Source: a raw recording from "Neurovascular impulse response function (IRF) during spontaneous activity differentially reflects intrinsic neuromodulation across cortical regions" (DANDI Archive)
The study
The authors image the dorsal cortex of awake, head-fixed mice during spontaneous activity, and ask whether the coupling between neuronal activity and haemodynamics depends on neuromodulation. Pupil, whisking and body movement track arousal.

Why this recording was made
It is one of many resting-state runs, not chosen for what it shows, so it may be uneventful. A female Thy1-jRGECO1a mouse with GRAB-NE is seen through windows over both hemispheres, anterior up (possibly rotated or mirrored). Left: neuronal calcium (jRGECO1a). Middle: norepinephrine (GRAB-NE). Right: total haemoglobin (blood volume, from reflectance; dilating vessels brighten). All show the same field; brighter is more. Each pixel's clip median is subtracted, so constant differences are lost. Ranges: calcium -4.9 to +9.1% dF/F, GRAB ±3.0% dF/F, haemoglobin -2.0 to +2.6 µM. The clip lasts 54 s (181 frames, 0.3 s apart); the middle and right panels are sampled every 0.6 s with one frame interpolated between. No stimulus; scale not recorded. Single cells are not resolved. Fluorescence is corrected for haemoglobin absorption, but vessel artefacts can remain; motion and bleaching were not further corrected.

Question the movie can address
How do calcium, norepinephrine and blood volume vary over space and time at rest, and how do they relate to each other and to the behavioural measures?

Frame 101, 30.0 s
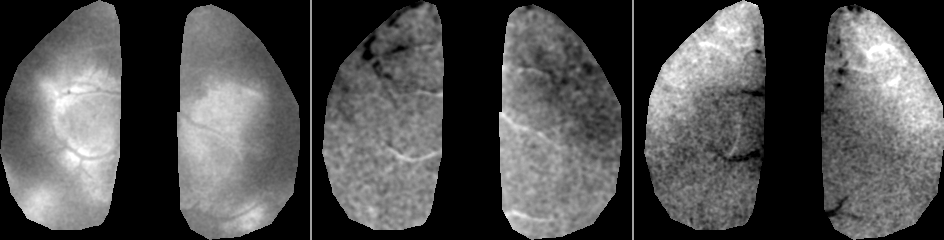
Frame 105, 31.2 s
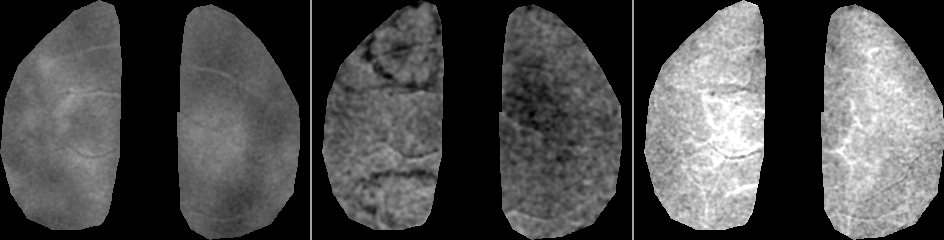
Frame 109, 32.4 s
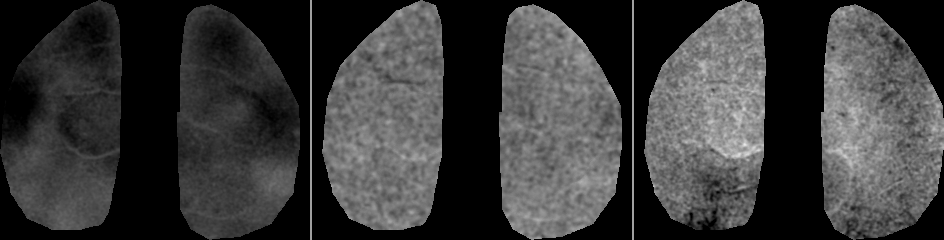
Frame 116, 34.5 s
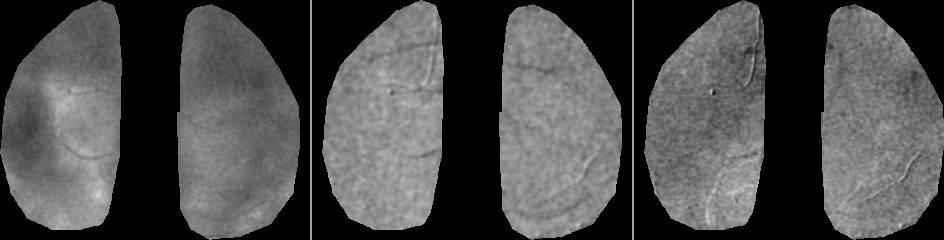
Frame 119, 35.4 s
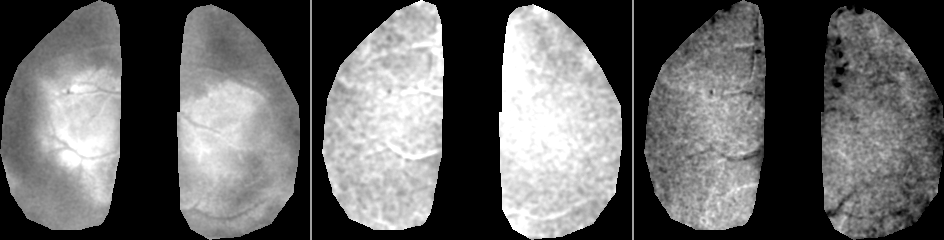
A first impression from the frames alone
Similar medial-central bursts occur with opposite GRAB-NE changes and with different surrounds: widespread filling when GRAB-NE falls, focal filling when it rises. Seen: the bursts peaking at 30.3 and 35.7 s have similar calcium peaks (7-8%). In the first, GRAB-NE falls and blood volume is high across most of both hemispheres at 30.6-31.2 s. In the second, GRAB-NE jumps at 35.4 s and stays raised, and at 36.6 s branching vessels fill over a surround near or below median. The burst at 51.9-54.0 s again combines late GRAB-NE elevation with low anterior blood opposite. Inference: norepinephrine may lower blood volume in the surround without blocking local dilation, sharpening the vascular map of the active area. This is a natural contrast within one clip that bears directly on the study question. Confounds: strong lateral activity at 29.1 s preceded only the first burst and could have driven its wide filling, haemoglobin absorption could create inverse GRAB-NE changes, and there are only three events.

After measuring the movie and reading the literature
Local brain activity explains most blood-map contrast
Two similar bursts of activity in the mouse cortex filled very different extents of the blood map, but where the blood went mostly followed where neurons had just been active; the norepinephrine signal went with a shift of the whole map, and we found no clear sign that it sharpened the map, though a modest effect cannot be excluded.

Untested first: no blockade clip was available and the control clips lack calcium, so the cause of any norepinephrine-linked blood change is open.

The reader saw something real. Two bursts of medial-central calcium of similar height (7.2%, 7.4%) sit in very different blood maps: almost the whole cortex is full at 30.6-31.2 s, only the centre stands out at 36.6 s. GRAB is low around the first and high after the second. But GRAB did not fall with the first burst; averaged change is positive in 3 of 3. Anterior and lateral blood was already rising at 28 s, after strong anterolateral calcium, whereas the other bursts followed quiet there. The centre was not spared: it rose 1.45 versus 0.62 uM. Burst-evoked contrast was about equal in bursts 1 and 2: 1.02 and 0.75 uM, or 0.98 and 1.08 with an independent core and another window.

Contrast follows local calcium. Calcium contrast alone predicts blood contrast at cross-validated R2 0.86, or 0.87 with GRAB. Leaving each burst out of both the region and the fit, 3 of 3 main bursts and 2 of 3 in another clip of this mouse are predicted; one is overpredicted (0.54 for 0.29 uM). On an axis chosen from calcium alone, it holds in 4 of 4 clips from three mice (R2 0.82, 0.69, 0.59, 0.28), above all shifted nulls, with blood lagging by 1.2 s. Finer maps are less well explained (0.31-0.43).

Norepinephrine does not significantly change the gain in 0 of 4 clips reaching significance, but this is not proof of absence. Injected sharpening of 0.25 per SD would be missed in both clips of this mouse. One clip has a positive trend (p 0.10), and GRAB improves contrast prediction in two of four. A modest effect remains possible.

There is also a whole-field offset, high near burst 1 and low around burst 2, inversely related to GRAB. In this clip its weight is alike in core and surround (-0.58, -0.56; CI of difference -0.46 to 0.38). The inverse relation is significant in only this one of four norepinephrine movies, and positive in one; it also appears in 1 of 2 mutant-sensor clips (r -0.64). The reader named that as a refuter. It does not disprove constriction; it shows such a correlation need not report norepinephrine.

The global relation is in the dataset abstract, and the sharpening idea is already in print as a suggestion (PMC10371106). What is left is a negative test of limited power.

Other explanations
A. NE constricts the surround and spares the centre (first reader). Against: core filling was also smaller in burst 2; core and far weights alike; gain interaction 0 of 4; in rec_16137779 a burst at 19.5 s with GRAB rising from -0.5 to +0.8% still raised far HbT by 0.58 uM. FOR, and not dismissed: in main an NE term lifts in-sample contrast R2 0.89 to 0.91, above all shifts; NE lifts cross-validated contrast R2 in 2 of 4 clips (0.69 to 0.78, 0.59 to 0.68; not in the other two); in rec_16137779 the weight is more negative in the less active region (-0.77 vs -0.31, CI -0.29 to 0.90); in rec_16137823 the gain trend is positive (p 0.10) and blood-map spatial SD correlates with NE (r 0.68), though there NE goes with MORE blood. My gain test has limited power: injected sharpening of 0.25 per SD is missed in both clips of this mouse (p 0.13, 0.16) and found in the other two; 0.5 per SD is found in 4 of 4. About 15% as a modest effect.
B. GRAB-blood inverse relation is optical or non-NE arousal physiology. For: in 1 of 2 mutant clips r is -0.64 at 1.8 s (main -0.57 at 2.4 s), with a pupil/movement episode; at 30.0 s GRAB and HbT maps anticorrelate (r -0.77). Against: in main, space-demeaned r is -0.04 and fast r 0.00; pupil-GRAB r 0.67; mutant space-demeaned r is positive (0.56, 0.64), so leakage there differs. About 35% as a material contribution.
C. Calcium crosstalk into GRAB: GRAB maps resemble calcium in bursts (r 0.6-0.7); PMC11177117 reports 3-9% crosstalk. About 40% for the local core excess only.
D. Motion/vessel edges: alternating-sign vessel edges seen, but regional changes are broad. Under 5% for HbT.

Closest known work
Nearest opened: PMC10371106 (passages): awake mouse barrel cortex, DSP-4. Its Discussion already proposes that global NE vasoconstriction redistributes blood to active areas and may form a centre-surround effect, citing earlier work (its ref 65, not opened), and says centre and surround were not mapped. Same hypothesis as the reader's; differs in being evoked, arteriole-level and lesion-based. Dandiset 001543 record abstract (opened): same data; NE-associated vasoconstriction added to calcium coupling. PMC12119086 (passages): GFP signals explain a large fraction of GRAB responses; same caution as the mutant control. PMC11177117 (passages): dual-fluorophore plus haemoglobin instrument, 3-9% crosstalk; GRAB-ACh rather than NE. PMC7758068 (abstract only): arousal state changes blood volume and coupling; sleep rather than bursts. Left as new: only the within-clip centre-surround test, which is negative but of limited power.

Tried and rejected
Opposite GRAB change at burst onset: rejected, positive in 3 of 3. More contrast with high GRAB: bursts 1 and 2 about equal, order depends on window. Circular core: leave-one-burst-out core and calcium-only axis give the same result. Fitting artefact: largest shifted R2 0.22 in-sample, below 0 cross-validated. Haemoglobin correction imprinting blood on calcium: unlikely for the contrast, because correlation peaks at 1.2 s in 4 of 4 clips and is lower at zero lag (0.16-0.40), although a small zero-lag part is not excluded. Excerpting: median subtraction removes constants only; 54 s is about 9% of the run, GRAB and HbT are at 0.6 s, and clipping trims peaks (HbT up to 7%), so absolute levels and the slow offset are the parts most exposed. Calcium and NE models of absolute whole-field HbT cross-validate poorly (R2 0.20, -0.25, 0.19, 0.05), so the offset is weakly constrained. Injected sharpening was the positive control.

